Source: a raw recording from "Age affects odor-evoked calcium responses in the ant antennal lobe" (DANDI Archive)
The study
The authors image the antennal lobe of living clonal raider ants (Ooceraea biroi) during odour delivery, asking whether odour coding differs between young, nurse-like ants (about two weeks old) and older, forager-like ants (about two months old). Five general odorants and two alarm pheromones were given at 3% or 48% in paraffin oil.

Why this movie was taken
It is one of many recordings across ages and odours, not chosen for what it shows. A 60-day-old clonal line B worker (ie1-DsRed, ObirOrco-QF2, 15xQUAS-GCaMP6s) receives 48% 4-methyl-3-heptanol, an alarm pheromone, triggered from 2.4 to 7.4 s. Two-photon GCaMP6s reports calcium in Orco-positive olfactory sensory axons in the glomeruli of the right lobe (up lateral, right anterior; the picture may be rotated or mirrored). Top row: mean of 4 planes 25-70 µm deep; bottom row: 85-130 µm. Left: fluorescence. Right: dF/F against the first 3 volumes (dark grey no change, brighter a rise, black a fall). 40 volumes, 1.21 s apart, 0 to 47.18 s; 0.385 µm per pixel. Only 8 of 33 planes are used, so some glomeruli are missed. Planes are aligned in x and y only: depth shifts can cause flicker or lobe-wide mottling, and bleaching slow dimming.

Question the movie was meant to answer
Does calcium in the lobe change around the odour, and if so where, when and for how long?

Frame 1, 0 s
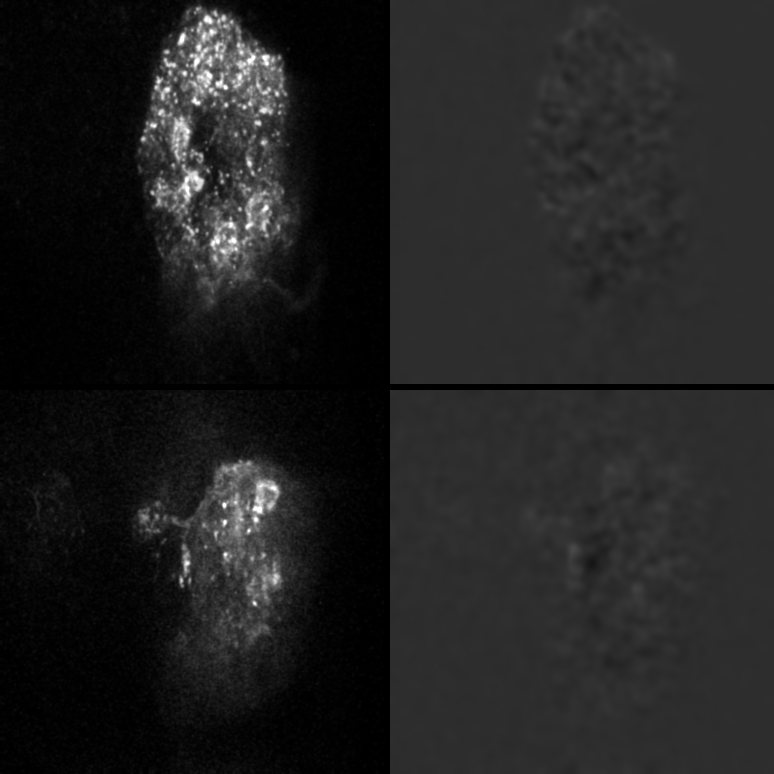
The antennal lobe is the ant's first olfactory relay. Sensory neurons in the antenna express odorant receptors together with the co-receptor Orco, and their axons converge on glomeruli, generally one receptor type to each. Odour binding opens the receptor-Orco channel, spikes travel down the axon, and calcium enters the terminals, where it drives transmitter release onto local and projection neurons. GCaMP6s sits in these Orco-positive axons, so a rise reports sensory input rather than the lobe's output, and its slow decay will outlast brief firing. The experiment asks which glomeruli a strong dose of the alarm pheromone 4-methyl-3-heptanol recruits in an old, forager-like worker, and for how long.

The lobe is now at rest, 2.4 s before the odour trigger. Resting fluorescence reveals its anatomy: the shallower slab is packed with bright puncta, probably axonal varicosities, around a dim core. Deeper, a narrow axon bundle links the main neuropil to a small, separate glomerular cluster. These bright spots reflect GCaMP level and axon density as much as calcium. The dF/F maps show only faint mottling, and a small paired light-dark patch at the deep lobe's edge looks more like slight tissue movement than activity. This volume also contributes to the baseline, so near-zero change is expected.

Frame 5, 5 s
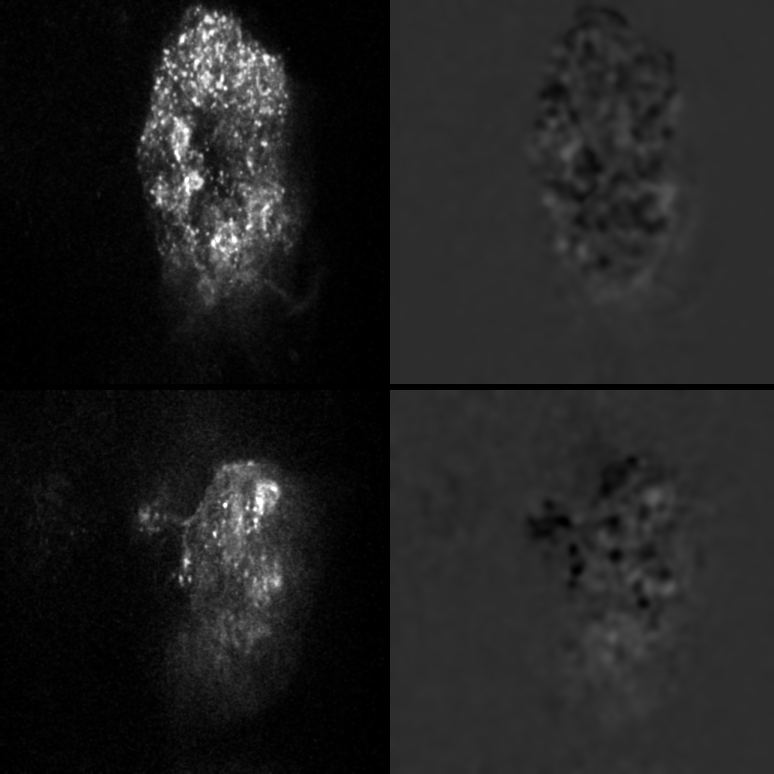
About 2.6 s into the odour trigger, the first local gains appear in the sensory axons, at the same moment as the brain starts to shift. A compact group of terminals midway along the deep lobe's anterior side, flat until 4 s, is now about 14% above rest. A deep lateral-anterior spot and the shallow slab's anterior margin have risen by about 20%. Odour-driven calcium entry would begin in such compact places, but at this size movement could also produce them.

Movement is clearly present. Deep dF/F falls at individual varicosities and across the small separate cluster and its axon bundle, with weak gains interleaved among the losses, and the cluster fades in the fluorescence. The brain has probably shifted in depth, carrying some axons out of the sampled planes and others in. The same varicosities already darkened at about 2.4 s, too early to blame on odour-driven inhibition. The ant may be moving in reaction to the odour, but this movie cannot show that.

A fainter, diffuse rise in the deep lobe's medial part, present at about 4 s and still there now, is less convincing, because it has no glomerular outline.

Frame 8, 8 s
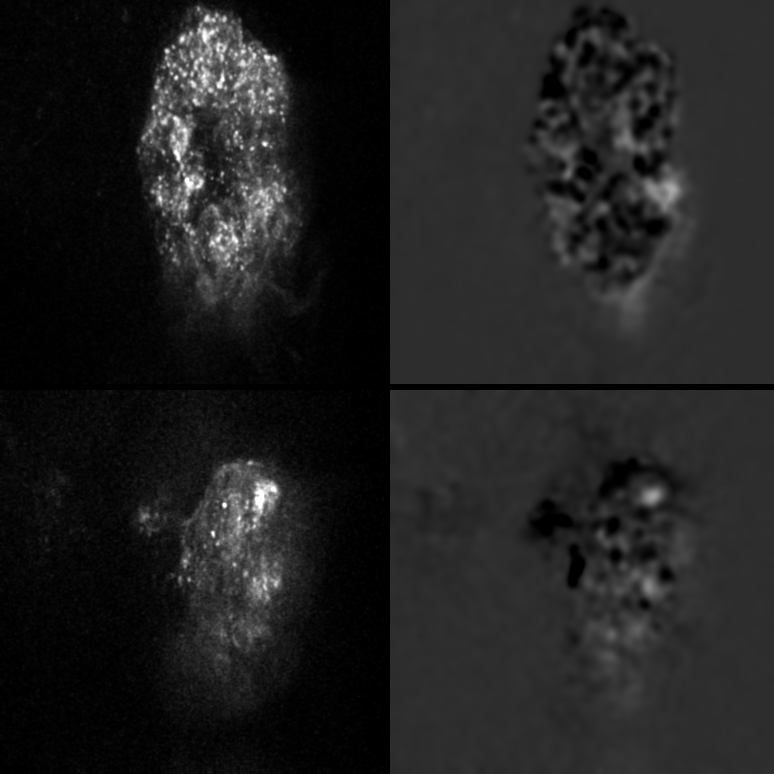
A group of sensory axon terminals midway along the deep lobe's anterior side has brightened through the odour, and it is the best candidate for pheromone input. It stands about 40% above rest at 8 s, about 1 s after the trigger ends, after climbing in every volume since 5 s. In another recording from this ant with the same pheromone and little early movement, the same group rises to a similar level by this time. With ethanol it gains only about 12%. Receptor neurons tuned to the pheromone probably converge there, and calcium is entering their terminals.

Two other patches are harder to interpret. A deep lateral-anterior spot brightens by 6 s and then stays level, and a patch on the shallow slab's anterior margin grows to nearly 80%. The lateral-anterior spot does not rise in the other pheromone recording, so it probably reflects movement. The shallow patch lies over a second glomerulus that responds there, but in the deeper slab, so their identity is uncertain.

The losses deepen in step: the separate cluster and its bundle keep darkening, shallow varicosities fall, and the lobe's rim brightens as a thin edge, so the displacement continues and distorts the size of every gain.

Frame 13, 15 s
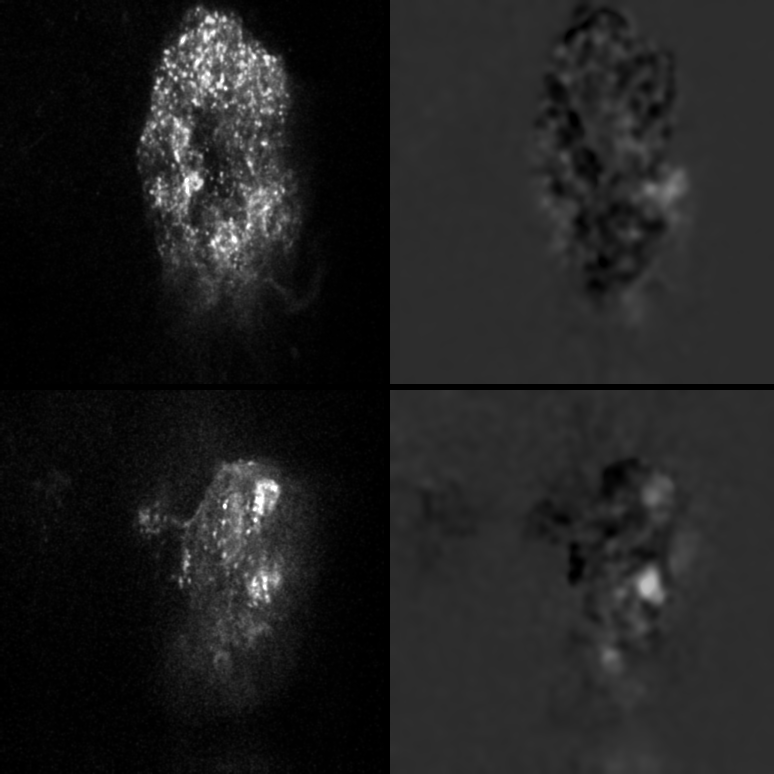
The brain moves back toward its starting depth, and the pheromone-sensitive terminals stand out as the drift eases. The displacement held to about 12 s and then relaxed: by 15 s the separate cluster and its bundle have largely recovered, shallow losses are milder and the bright rim has nearly gone. The mid-anterior group of deep terminals does the opposite of a drift signal. It strengthens as the losses shrink, from about 50% above rest at 11-12 s to nearly 90% at 15 s, filling a compact, glomerulus-sized area. Its rise began during the trigger, so the peak at 15 s probably combines sustained calcium with better alignment and is not a late onset. The same group also stays bright well past the trigger in this ant's other trial with this pheromone. Prolonged calcium after odour offset is known in fly receptor-neuron axons (PMC5960692); lingering odour could also sustain it.

The other patches fade with the displacement. The deep lateral-anterior spot loses about a third of its gain, and the shallow anterior patch falls from about 100% to 50%. Most of their earlier brightness was therefore probably resectioned tissue, although a real response may remain in the shallow patch.

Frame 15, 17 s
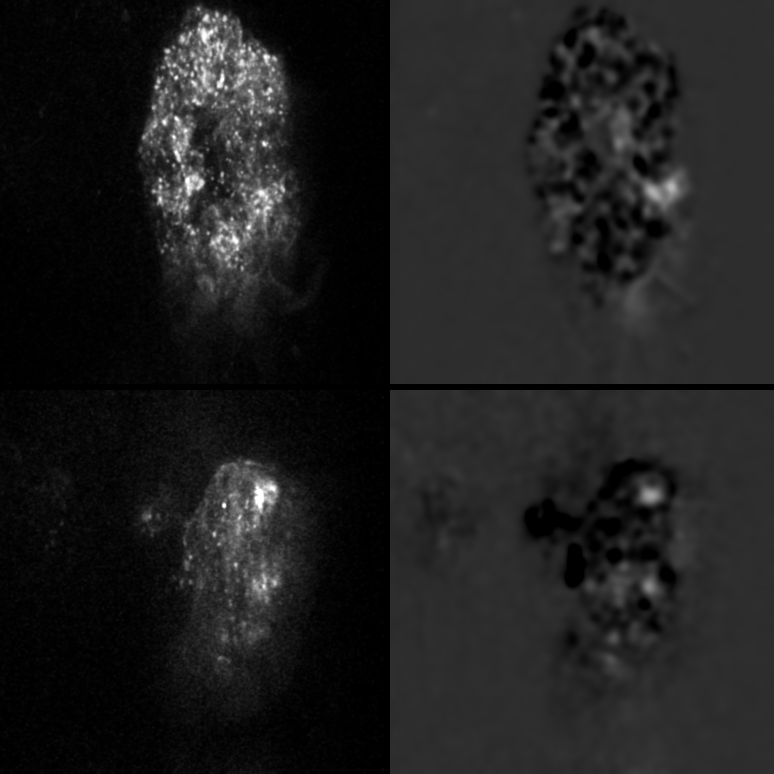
The ant's brain has jumped again, almost certainly in depth, and this second displacement tests which patches report calcium in the sensory axons. At 16 s the lobe was still settling: shallow losses were mild, the mid-anterior deep group of terminals stayed more than 80% above rest, and a weaker patch grew toward the medial end. By 17 s, a single volume later, the separate cluster and its bundle have gone dark, the bundle has dropped out of the fluorescence, and losses pepper both slabs, much as around 8 s.

The lateral-anterior deep spot brightens with the jump, so it follows position and is probably not odour-driven. The shallow anterior patch nearly doubles its gain, from about 40% to 75%, so much of it also depends on which terminals the planes cut. The mid-anterior group falls to about 35% in the same volume. Calcium does not clear from terminals in step with a tissue jump, and GCaMP6s decays more gradually, so this drop is lost alignment. Its gain was largest when the lobe lay closest to its baseline depth, which supports real calcium there.

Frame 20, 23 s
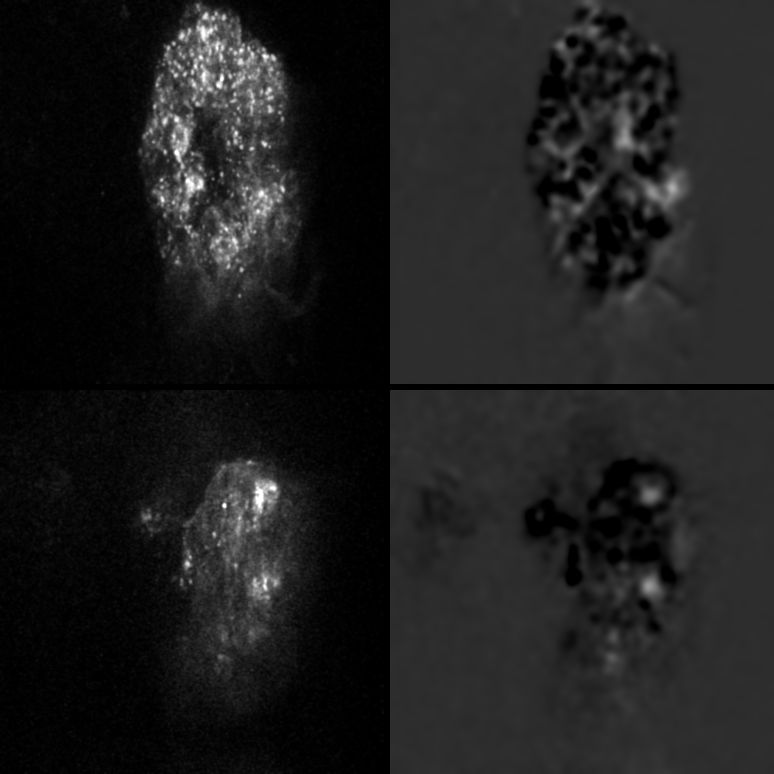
The pheromone-sensitive terminals stay bright while the antennal lobe remains displaced. The mid-anterior deep group regains about 65% at 19 s, when the separate cluster briefly recovers, and is still nearly 50% above rest at 23 s with the cluster dark again. Its gain therefore survives in both tissue positions, although alignment sets its size. A response lasting 16 s beyond the trigger is long, but the same group holds its gain at least this long in this ant's other trial with the pheromone, so the persistence fits lingering odour or slowly adapting receptor neurons.

Much of the remaining pattern reflects which axon terminals the planes cut. After the jump at 17 s, shallow losses deepen by 18 s and then fluctuate. By 23 s, ring-like glomerular outlines are clearer in the shallow fluorescence, and a thin fibre at the medial end leaves a paired light-dark trace in dF/F, as a shifted structure would. The streak of gain in the dim core, stronger since 18 s, rises and falls with the displacement and is probably newly sectioned neuropil. The shallow anterior patch has weakened since 17-18 s without vanishing.

The varicosities on the deep lobe's posterior edge, nearly halved at 17 s, have recovered about half of that loss while the cluster stays dark.

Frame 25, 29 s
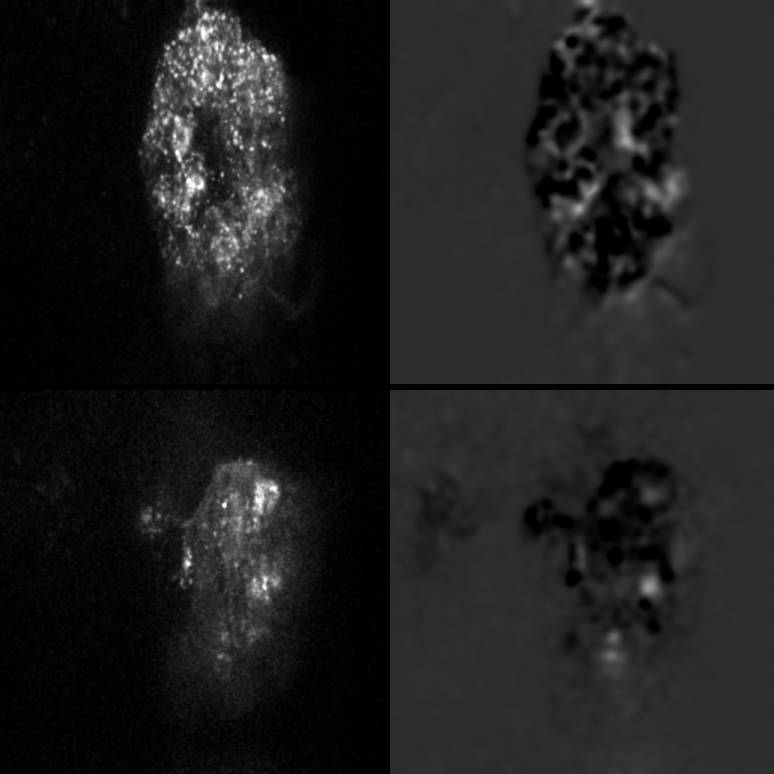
The mid-anterior deep terminals hold a steady gain of 40-50% about 22 s after the trigger ended, and no new glomerulus is recruited. GCaMP6s signals usually clear within seconds once firing stops, so this plateau implies continued firing, perhaps from lingering pheromone, or calcium that clears slowly. Resectioning alone is a poor explanation, because the same place lights up and stays lit in another recording of this ant with the same pheromone. The shallow anterior patch declines unevenly from about 65% to 50%, and the streak in the dim core continues to vary with the displacement.

The axon varicosities along the posterior edge behave differently from their surroundings. Their elongated part has climbed from about 20% below rest at 23 s to its resting level at 29 s, while two small varicosities at its medial end are still dim, giving a paired light-dark trace. Losses in the separate cluster and its bundle ease only slightly and the lateral-anterior deep spot dims, so a small tissue shift contributes. A local rise in calcium is also possible.

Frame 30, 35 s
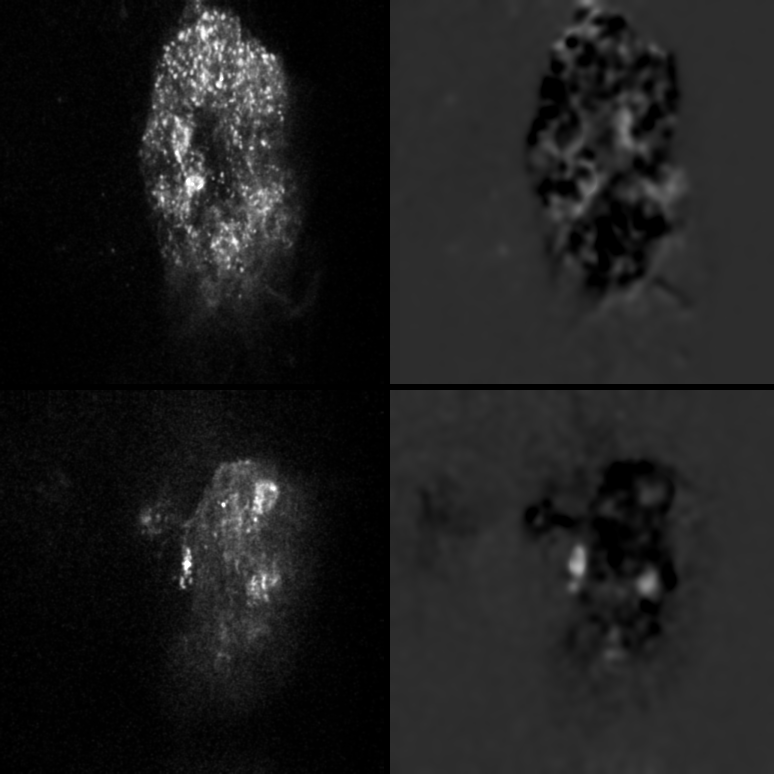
A small group of sensory axon varicosities on the deep lobe's posterior edge brightens steadily, most likely through local calcium entry. From resting level at 29-30 s the elongated part climbs to nearly 50% above rest by 35 s, and the small varicosities at its medial end pass from a loss to a gain in the last volume. They are the same varicosities, in the same arrangement, that were visible at rest, and now they shine brighter than they did then. The paired light-dark trace of the past few seconds therefore reflects neighbouring varicosities rising at different times more than one structure sliding sideways. Meanwhile the separate cluster, its bundle and the shallow losses change little, so another lobe-wide jump is unlikely, although slow local deformation could still help.

This graded rise would fit increasing firing in a few axons. Passing resting level more than 20 s after the trigger makes direct odour drive unlikely, and this ant's other recording with the pheromone shows no such rise. Spontaneous firing is possible.

The pheromone-sensitive mid-anterior group stays 40-50% above rest, and the weak medial patch fades slightly.

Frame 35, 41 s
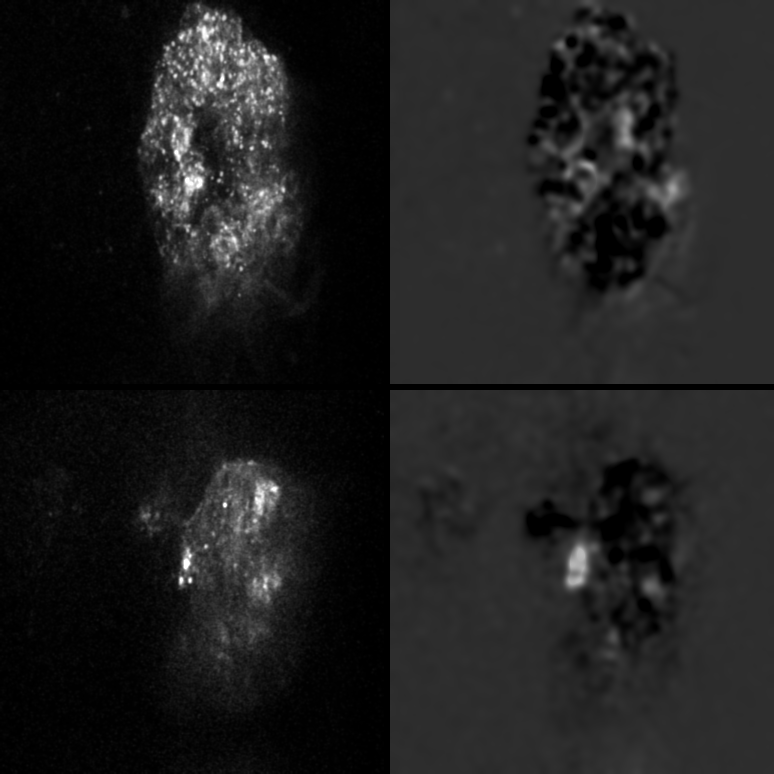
The posterior-edge axon varicosities reach a strong gain by 36 s and keep it through a small step of the tissue, which favours calcium over movement. The elongated varicosity and the two small ones beside its medial end keep the arrangement they had at rest, each simply brighter, as a shared rise in calcium would do. The gain dips only briefly at 38 s and is about 65-70% above rest by 41 s.

The step itself comes between 36 and 38 s. Within one volume the mid-anterior deep group drops from about 50% to 25%, the lateral-anterior deep spot brightens again, and shallow losses deepen; the separate cluster loses its remaining lighter centre. Opposite changes at one moment mark displacement, so the mid-anterior drop is lost alignment and not calcium clearance. That group then stays 20-30% above rest. The shallow anterior patch gains again as the lobe moves, from about 30% to nearly 60%, as it did with the earlier jump. A faint glow beyond the shallow lobe's medial end lasts only around 38 s and is probably motion.

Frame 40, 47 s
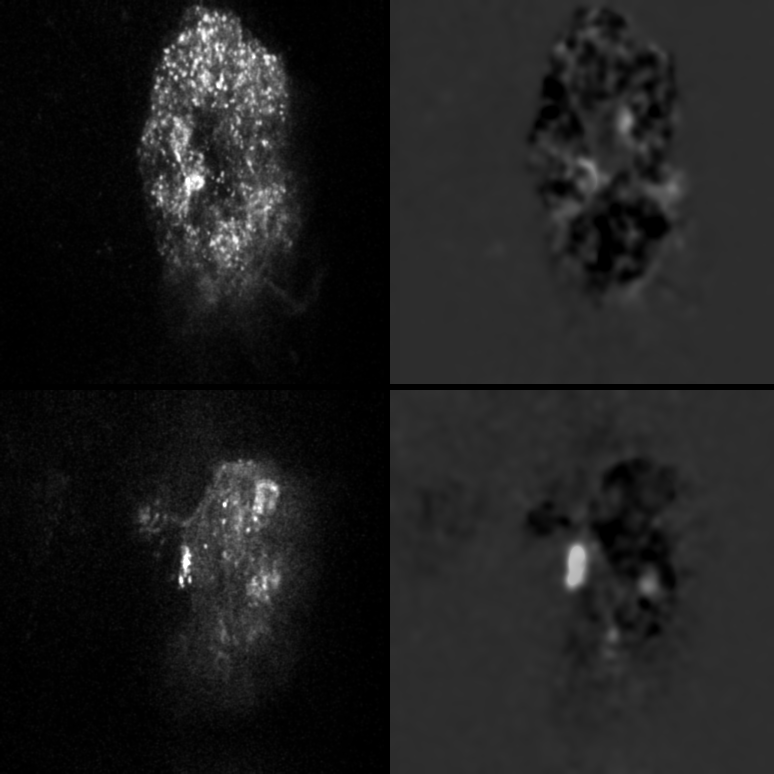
The antennal lobe partly returns toward its baseline depth, while the posterior-edge axon varicosities stay bright, so their gain is probably sustained calcium. By 44 s the bundle to the separate cluster is visible again in the fluorescence, the cluster's loss eases, and losses lighten in both slabs; the shallow ones deepen slightly again by 46-47 s. The lateral-anterior deep spot falls back to about its resting level, as expected of a position signal. The posterior-edge gain instead strengthens to 80-90% above rest and holds. Its individual varicosities remain distinct in the fluorescence, in their resting arrangement. A few axons firing spontaneously could do this; a tilt or local deformation is less likely but not excluded.

The mid-anterior deep group recovers slightly as the bundle reappears and ends about 35% above rest. The shallow anterior patch persists at about 35-45%.

Over the whole movie, the mid-anterior group shows the most credible pheromone response. It begins to rise during the trigger, is strongest when the lobe is nearly realigned at 15-16 s, and declines without returning to rest. The same terminals respond to this pheromone in a second recording from this ant. Repeated displacement and unsampled planes mean that other responses could have been missed.

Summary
Orco-positive sensory axons carry odour information from the antenna into glomeruli, and GCaMP6s reports calcium in their terminals. Here, a strong alarm pheromone most probably recruited one compact group of terminals midway along the deep lobe's anterior side. It began to rise at about 5 s, stood about 40% above rest at 8 s and nearly 90% at 15 s, and was still about 35% above rest at 47 s. In a second recording from this ant with the same pheromone, the same place rose by about 7-8 s, reached about 60% and lasted to the end. Ethanol raised it by no more than about 17%, fading by about 22 s.

Brain movement accounts for much of the other change. Losses began at about 2.4 s and deepened by 8 s, eased by 15-16 s, returned abruptly at 17 s and largely persisted until partial recovery from 44 s; bleaching may have added slow dimming. A deep lateral-anterior spot followed tissue position. A shallow anterior patch appeared at 5-6 s and persisted, but grew with each displacement. Varicosities on the deep lobe's posterior edge fell during the early displacement and again at 17 s, recovered to rest by about 29-30 s, and then rose to 80-90% above rest, the movie's strongest late gain. They kept their arrangement, so this is probably local calcium entry.

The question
Yes, probably: calcium rises around the odour in the mid-anterior deep terminals, from about 5 s, and lasts for at least 40 s. Its size and fine time course are uncertain, because depth shifts alone cut the gain abruptly at 17 and 38 s, and because the early rise coincides with movement. The repeat in the same ant is the main reason to call it odour-driven. The shallow anterior patch may be a second response: a second glomerulus responds below it in the repeat, but in the deeper slab, so resectioned terminals are at least as likely. The posterior-edge rise comes too late for direct odour drive and does not recur in the repeat. With 25 planes unused and repeated depth shifts, other weak, brief or unsampled responses cannot be excluded, and one ant cannot address age.

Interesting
1. The mid-anterior terminals stay active for tens of seconds after a 5 s trigger. Lingering pheromone or slow adaptation could sustain firing; fly receptor-neuron axons also show prolonged calcium after odour offset (PMC5960692). Moderate to high confidence in the response, low in its cause. Repeated trials at both doses, with a photoionisation detector measuring odour clearance and full three-dimensional registration, would test it.

2. The posterior-edge varicosities end much brighter than at 0 s, with the lobe partly realigned. A few axons may fire spontaneously or be released from presynaptic inhibition. Moderate confidence that it is calcium, low in the cause. Tracking them through all 33 planes against the DsRed signal, if it labels the lobe, and in blank trials, would test it.

3. The brain shifts near odour onset and jumps again at 17 s. This pheromone unsettles clonal raider ants, which are first attracted and then move away (PMC9941220), so muscle contraction in an alarm reaction could move the brain. The link is a guess: a smaller shift follows ethanol at a similar time, and the other pheromone trial in this ant moved little until about 31 s. Filming the legs and antennae during odour and solvent trials would test it.

